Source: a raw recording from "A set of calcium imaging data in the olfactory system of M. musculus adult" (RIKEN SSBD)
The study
In vivo two-photon GCaMP imaging at several levels of the adult mouse olfactory system (sensory neuron cell bodies, their axon terminals in glomeruli, mitral/tufted cells), comparing activity during different nasal airflows and during odors at several dilutions.

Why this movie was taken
It is one of a series pairing benzaldehyde or valeraldehyde (both 1:100) with periodic or continuous airflow. Here it is benzaldehyde with periodic airflow, one artificial sniff per 0.6 s; odor, dilution and airflow are inferred from file labels. The signal is from mitral/tufted cells, probably dendrites in glomeruli (inferred); the GCaMP variant is not recorded. Both panels show the same 509 x 24 µm strip, 0.66 µm per pixel. Top: fluorescence, gray. Bottom: dF/F against the mean of 47-52 s; black no change, red +30%, yellow +80%, white +150% or more, blue -25%, cyan -50%. 207 frames, 0.106 s apart, each the mean of 3 scans, cover 47.0-68.8 s of a 76 s recording. Odor onset, about 54 s, is only inferred from other trials' signals. There is no motion or bleaching correction, so movement or focus drift can look like a signal. Nobody chose this recording for its content; it may be uneventful.

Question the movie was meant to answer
Does mitral/tufted cell calcium along the strip change with the sniff cycle or around the odor period, and if so where, when and in which direction?

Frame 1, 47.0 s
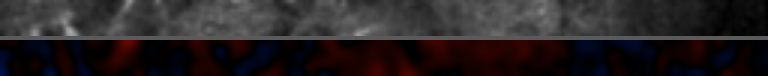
Mitral and tufted cells are the output neurons of the olfactory bulb, and this strip probably crosses their apical dendrites where these branch inside glomeruli. In the mouse, each glomerulus collects axons from sensory neurons expressing one odorant receptor. Those axons release glutamate onto the dendritic tufts, directly and through external tufted cells, while periglomerular and granule cells inhibit them. Depolarization and spikes let calcium in, and GCaMP reports this with a lag of tenths of a second. Sensory neurons can also respond to airflow pressure itself, so each 0.6 s artificial sniff could drive the bulb even without odor. The experiment asks how benzaldehyde adds to, or suppresses, that rhythm.

The network now appears to be at its pre-odor baseline. GCaMP fills broad, hazy patches of neuropil, probably glomerular tufts, with a few brighter processes near one end and little signal at the other. Calcium sits slightly above the reference mean through the middle of the strip and slightly below it in scattered spots, all weaker than about 30%. The broad rise could be one phase of the sniff cycle, spontaneous activity or slight focus drift; a single frame cannot tell, and it falls within the window that defines the baseline.

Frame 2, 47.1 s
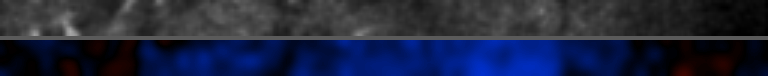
The neuropil that probably holds mitral and tufted cell tufts dims along most of the strip. GCaMP signal falls from slightly above the reference mean to about 10-15% below it in one frame, most deeply in a broad stretch away from the bright processes, which keep their place and stay at baseline.

The tufts are probably entering a trough between sniff-driven inputs, with glutamate release paused, periglomerular inhibition perhaps curbing it further, and pumps clearing calcium. A baseline mean that includes sniff peaks puts such troughs below zero. The fall is fast but small, within reach of a quick GCaMP, and no sideways movement accompanies it. A brief focus shift remains possible in a single frame. However, in trials of this series with continuous airflow the same strip shows no comparable rhythm before odor, so pulsed airflow is the likelier cause than breathing movement. Recurrence every 0.6 s would confirm it. Odor is not yet expected.

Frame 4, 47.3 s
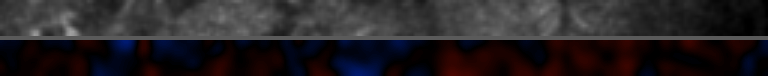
The tufts in the deepest stretch sink further and then recover abruptly, as expected if the next sniff-driven input reaches them. GCaMP there falls to roughly 22% below the reference mean at 47.2 s, then rises slightly above it within one frame. Elsewhere most neuropil returns near baseline, though a patch nearer the middle stays low. Renewed glutamate release from sensory axons probably depolarizes the mitral and tufted dendrites and reopens their calcium channels.

The deep dip stops sharply at a dark gap in the neuropil, probably a border between glomeruli. The tufts beyond it dipped by only about 5% and turned up a little earlier. Such compartment-wise depth and timing favour local input over a focus shift, which should dim both sides together. One dip and recovery does not by itself establish a 0.6 s rhythm.

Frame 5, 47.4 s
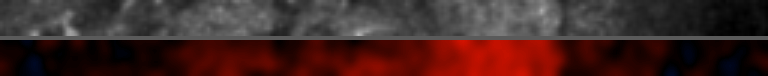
The dendritic tufts just before the gap now carry a clear rise in calcium, probably because a sniff has made their sensory axons release glutamate. GCaMP there climbs from slightly above the reference mean to about 22% above it in one frame, completing a swing of roughly 45 percentage points since the 47.2 s trough. Mitral and tufted cells can amplify such input within a glomerulus through shared excitation, which might explain the steep rise.

The strongest rise fills a stretch about 85 µm long, close to the 78 µm median effective diameter of mouse glomeruli [PMC12686850], and ends at the same dark gap that bounded the dip. Tufts toward the bright processes rise about half as much or less, while those beyond the gap change by only a few percent. This strengthens the case for a compartment with its own airflow sensitivity, since odor is not yet expected. Other compartments brighten with it, as a sniff shared by many receptors would predict, whereas the bright processes do not. Another trough near 47.8 s would support the sniff rhythm.

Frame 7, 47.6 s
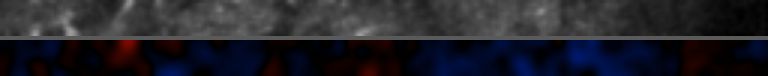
The calcium rise in the mitral and tufted tufts ends, as it should if glutamate release pauses between sniffs while pumps and buffers clear calcium. GCaMP just before the gap is still about 16% up at 47.5 s, then slightly below the reference mean by 47.6 s. Toward the middle, tufts around a bright process are marginally higher at 47.5 s than a frame before, so they peak slightly later, perhaps because separate glomeruli receive input at different phases of the sniff.

The fall is steep, but the swing is modest and nearly sinusoidal, and in other work GCaMP6f signals from the bulb follow the sniff [PMC7378796]. It therefore need not be tissue movement, and the processes and gap hold their place. A slanted process near the bright end is still slightly raised, as if later in the cycle. Tufts just beyond the gap are already as low as their neighbours or lower, consistent with an earlier phase rather than a shared one. The timing fits a 0.6 s cycle, provided the tufts sink further by about 47.8 s.

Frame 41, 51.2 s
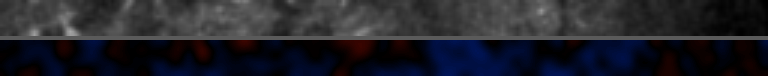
The tufts of the mitral and tufted cells are still following the sniff rhythm, with no lasting change in calcium. Just before the gap, GCaMP again falls about 22% below the reference mean at 50.8 s, reaches about 24% above it at 51.0 s and is slightly below it now. Trough and peak come 3.6 s after those at 47.2 and 47.4 s, or six sniffs, with similar amplitude; the cycles between repeat every 0.6 s.

The tufts also keep their order. Those beyond the gap lead by about 50 ms, half a frame, while those around the bright process toward the middle lag by about 20 ms. Their cycles are smaller, near +/-8% and +/-16%. Such offsets fit glomeruli with their own sniff phase and strength of airflow drive, as described for sensory axon terminals elsewhere. The bright processes barely cycle, and trials of this series with continuous airflow lack the rhythm, so pulsed airflow reaching the sensory neurons is a better explanation than breathing movement or a tilted focus shift.

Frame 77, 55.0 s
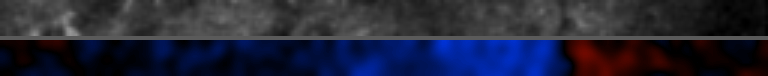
The mitral and tufted tufts still cycle with the sniff and show no odor response yet, about 1 s after the inferred odor onset. Just before the gap, GCaMP runs from about 23% below the reference mean at 54.4 s to 22% above it at 54.6 s and down again by 54.9 s, the same swing and timing as before. The low level now is therefore a trough of the rhythm, not evidence that benzaldehyde inhibits these tufts.

Across the gap, the tufts have moved from about -5% to about +7%, while their neighbours remain near -15%. This contrast looks like early excitation but is the usual lead of that compartment, caught on its upstroke: its peaks in earlier sniffs reach the same height. Either the odor has not reached the epithelium or its concentration is still below what these receptors detect. Other trials of this series also start responding at different times, so the valve or the delivery line, not the tissue, may set the delay.

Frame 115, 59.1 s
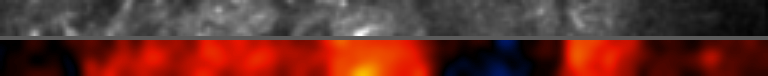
The mitral and tufted cells are responding strongly, probably to benzaldehyde. At about 55.6 s calcium rose across nearly every compartment within two or three frames, and the sniff rhythm has continued on top of it. The abrupt, shared start suggests odor reaching the sensory neurons with one sniff.

The compartments then diverged. The broad patch between the bright processes and the middle jumped to about +130% at 55.8 s, sank below +10% by 56.7 s, then rebuilt to about +70% by 58.8 s. The dim end peaked near +90% and faded to sniff peaks near +30%. Tufts around the bright middle process and those beyond the gap kept peaks near +120% at every sniff, falling only to about +20-40% between them. Tufts just before the gap peak near +65% and return to baseline, about 65 ms earlier in the cycle than before odor. Receptor affinity probably sets much of this, with adaptation or feedback inhibition cutting short the patch's first response. A small spot toward the dim end, perhaps a cell body, stays about 20-35% up throughout.

The bright processes at the other end change by less than 10% or so, and the gap holds its place, so focus drift alone is unlikely.

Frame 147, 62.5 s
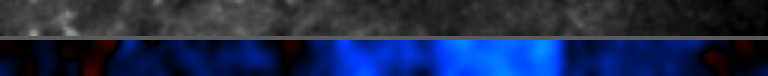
The mitral and tufted tufts have gone from odor excitation to suppression. Excitation held through the sniff peak at 61.2 s, the tenth since it began, with peaks near +60% before the gap and +115-120% around the middle process and beyond the gap. Calcium then fell past baseline within about half a second, and the sniff due near 61.8 s left no peak.

Just before the gap, GCaMP now stays about 30-40% below the reference mean, under the pre-odor troughs near -23%, and swings only about 12 points instead of 45. Tufts around the bright process sit about 20-25% down, and those beyond the gap 10-17%. The small peak that remains, near 62.3 s, keeps the pre-odor timing, so pulsed airflow has probably continued.

This abrupt end after about 6 s, matched in other trials of the series, suggests odor offset rather than gradual adaptation. Sensory axons probably release less glutamate than at rest afterwards; elsewhere, suppression of these cells nearly always comes with reduced glutamate input [PMC8059884]. Lingering periglomerular and granule inhibition may add to it. A similar suppression follows odor under continuous airflow, so a halted sniff is not needed.

Bright processes at one end stay near baseline and the gap holds its place, arguing against general bleaching or drift.

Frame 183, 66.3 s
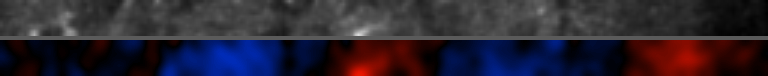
The mitral and tufted tufts have come out of suppression, sniff by sniff, and the rhythm has returned larger than before odor. Just before the gap, peaks climb from -29% at 62.3 s to -2% at 63.0 s, +20% at 63.6 s, +28% at 64.2 s and about +40% from 65.4 s, with troughs back near -18%; before odor they ran between about -23% and +24%. Each peak keeps the old timing, so the same airflow is regaining its effect. Tufts around the bright process now peak near +55%, with the brightest process itself near +95%. The current low level before the gap is a sniff trough.

Recovery within seconds makes the suppression reversible, so bleaching cannot explain it. Sensory axons probably regained responsiveness and inhibition relaxed as benzaldehyde cleared; rebound excitation or residual odor could raise the peaks.

Recovery is uneven. The broad patch nearer the bright processes has only its original small rhythm and stays slightly depressed. Tufts toward the dim end, nearly silent before odor, now peak at about +15-20% some 150 ms after their neighbours and are lowest as those rise. Delayed input or inhibition could produce this; uniform focus drift could not.

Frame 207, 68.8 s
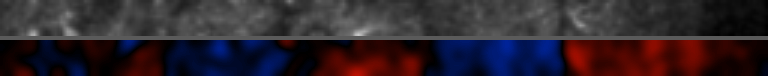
The mitral and tufted tufts still follow each sniff more strongly than before odor, so the network has recovered its rhythm but not its earlier state. Just before the gap, GCaMP climbs from about -15% at 68.2 s to +44% at 68.4 s and is back near -12% by 68.7 s, much as it was 2-3 s ago. Tufts around the bright process again average about +55% at their peaks, up to about +90% along the process itself, and return close to baseline between sniffs, as they have since 65.7 s. The enlargement is thus mainly phasic, and favours a stronger response to each sniff over a steady residue of odor. Relaxed inhibition, rebound of the sensory axons or altered airflow could all cause it.

The next sniff begins at 68.8 s, with the tufts beyond the gap already rising while their neighbours remain low. Tufts toward the dim end have kept growing, to peaks near +30%; they peak last, at about 68.6 s, and stay above baseline throughout the cycle, which favours delayed input over inhibition. This reproducible order suggests glomerulus-specific sniff timing. Tissue movement is an unlikely cause, since the bright processes do not cycle.

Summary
Mitral and tufted cells carry the bulb's output. Sensory axons sorted by odorant receptor excite their apical tufts in glomeruli, and local inhibitory cells restrain them. GCaMP here probably reports calcium in those tufts.

From 47 to about 55.5 s the tufts followed the 0.6 s sniff, most strongly just before the dark gap, between about -23% and +24%. At about 55.6 s calcium rose in nearly every compartment within a few frames. The broad patch nearer the bright processes reached about +130% and the dim end +90%; the patch collapsed within a second and then partly rebuilt, while the dim end faded. Tufts around the middle process and beyond the gap kept sniff peaks near +120%. After ten sniffs, about 6 s, excitation ended abruptly near 61.5 s. Suppression followed, to about -40% before the gap, with one sniff peak missing and the next very small. From 63.0 s the rhythm regrew sniff by sniff, in its old phase, to larger peaks that lasted to 68.8 s. The abrupt end suggests odor offset.

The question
Yes. Calcium signal follows the sniff cycle, strongest before the gap: a trough at 47.2 s and peak at 47.4 s recur six sniffs later, at 50.8 and 51.0 s. Around the odor period it rises from about 55.6 to 61.5 s, most around the bright process near the middle and beyond the gap. It then falls below baseline, deepest before the gap at about 62.1 s, and rhythmic activity returns from 63.0 s, enlarged by 65.4 s. The bright processes near one end change little. A second benzaldehyde trial repeats the pattern with an onset about 0.6 s earlier, and trials with continuous airflow lack the rhythm outside the odor period, so pulsed airflow, not breathing movement, drives it. Without stimulus records or clean-air controls, assigning the rise to benzaldehyde itself still rests on the file labels.

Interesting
1. After odor the tufts fall below their pre-odor troughs and the rhythm nearly vanishes for about 1.3 s, most obviously in the compartment that followed airflow best. Suppression also follows odor under continuous airflow, so it does not need the sniff to stop. Sensory axons left less active, or lingering inhibition, could cause it. The loss is clear; its cause is uncertain. Imaging sensory axon terminals or glutamate alongside the tufts, with periglomerular inhibition blocked, would separate these.

2. Compartments differ in timing, and odor changes it. Before odor, tufts beyond the gap lead by about 50 ms; during odor, those before the gap peak about 65 ms earlier than they had and the lead disappears. After benzaldehyde the dim end lags its neighbours by about 150-200 ms, in both periodic trials but not after valeraldehyde. Glomeruli may have their own sniff phase, reset by odor according to receptor sensitivity and local inhibition. I am fairly sure of the offsets, less of the cause. Faster line scanning and a range of concentrations would test it.

3. Peaks after odor exceed those before it, about +40% against +24% before the gap, for at least 3 s, and similarly in the other three periodic trials. Residual odor, rebound or a short-lived gain in airflow sensitivity could explain this; the troughs' return to near baseline around the middle process argues for gain. Clean-air controls and a photoionization detector would help.

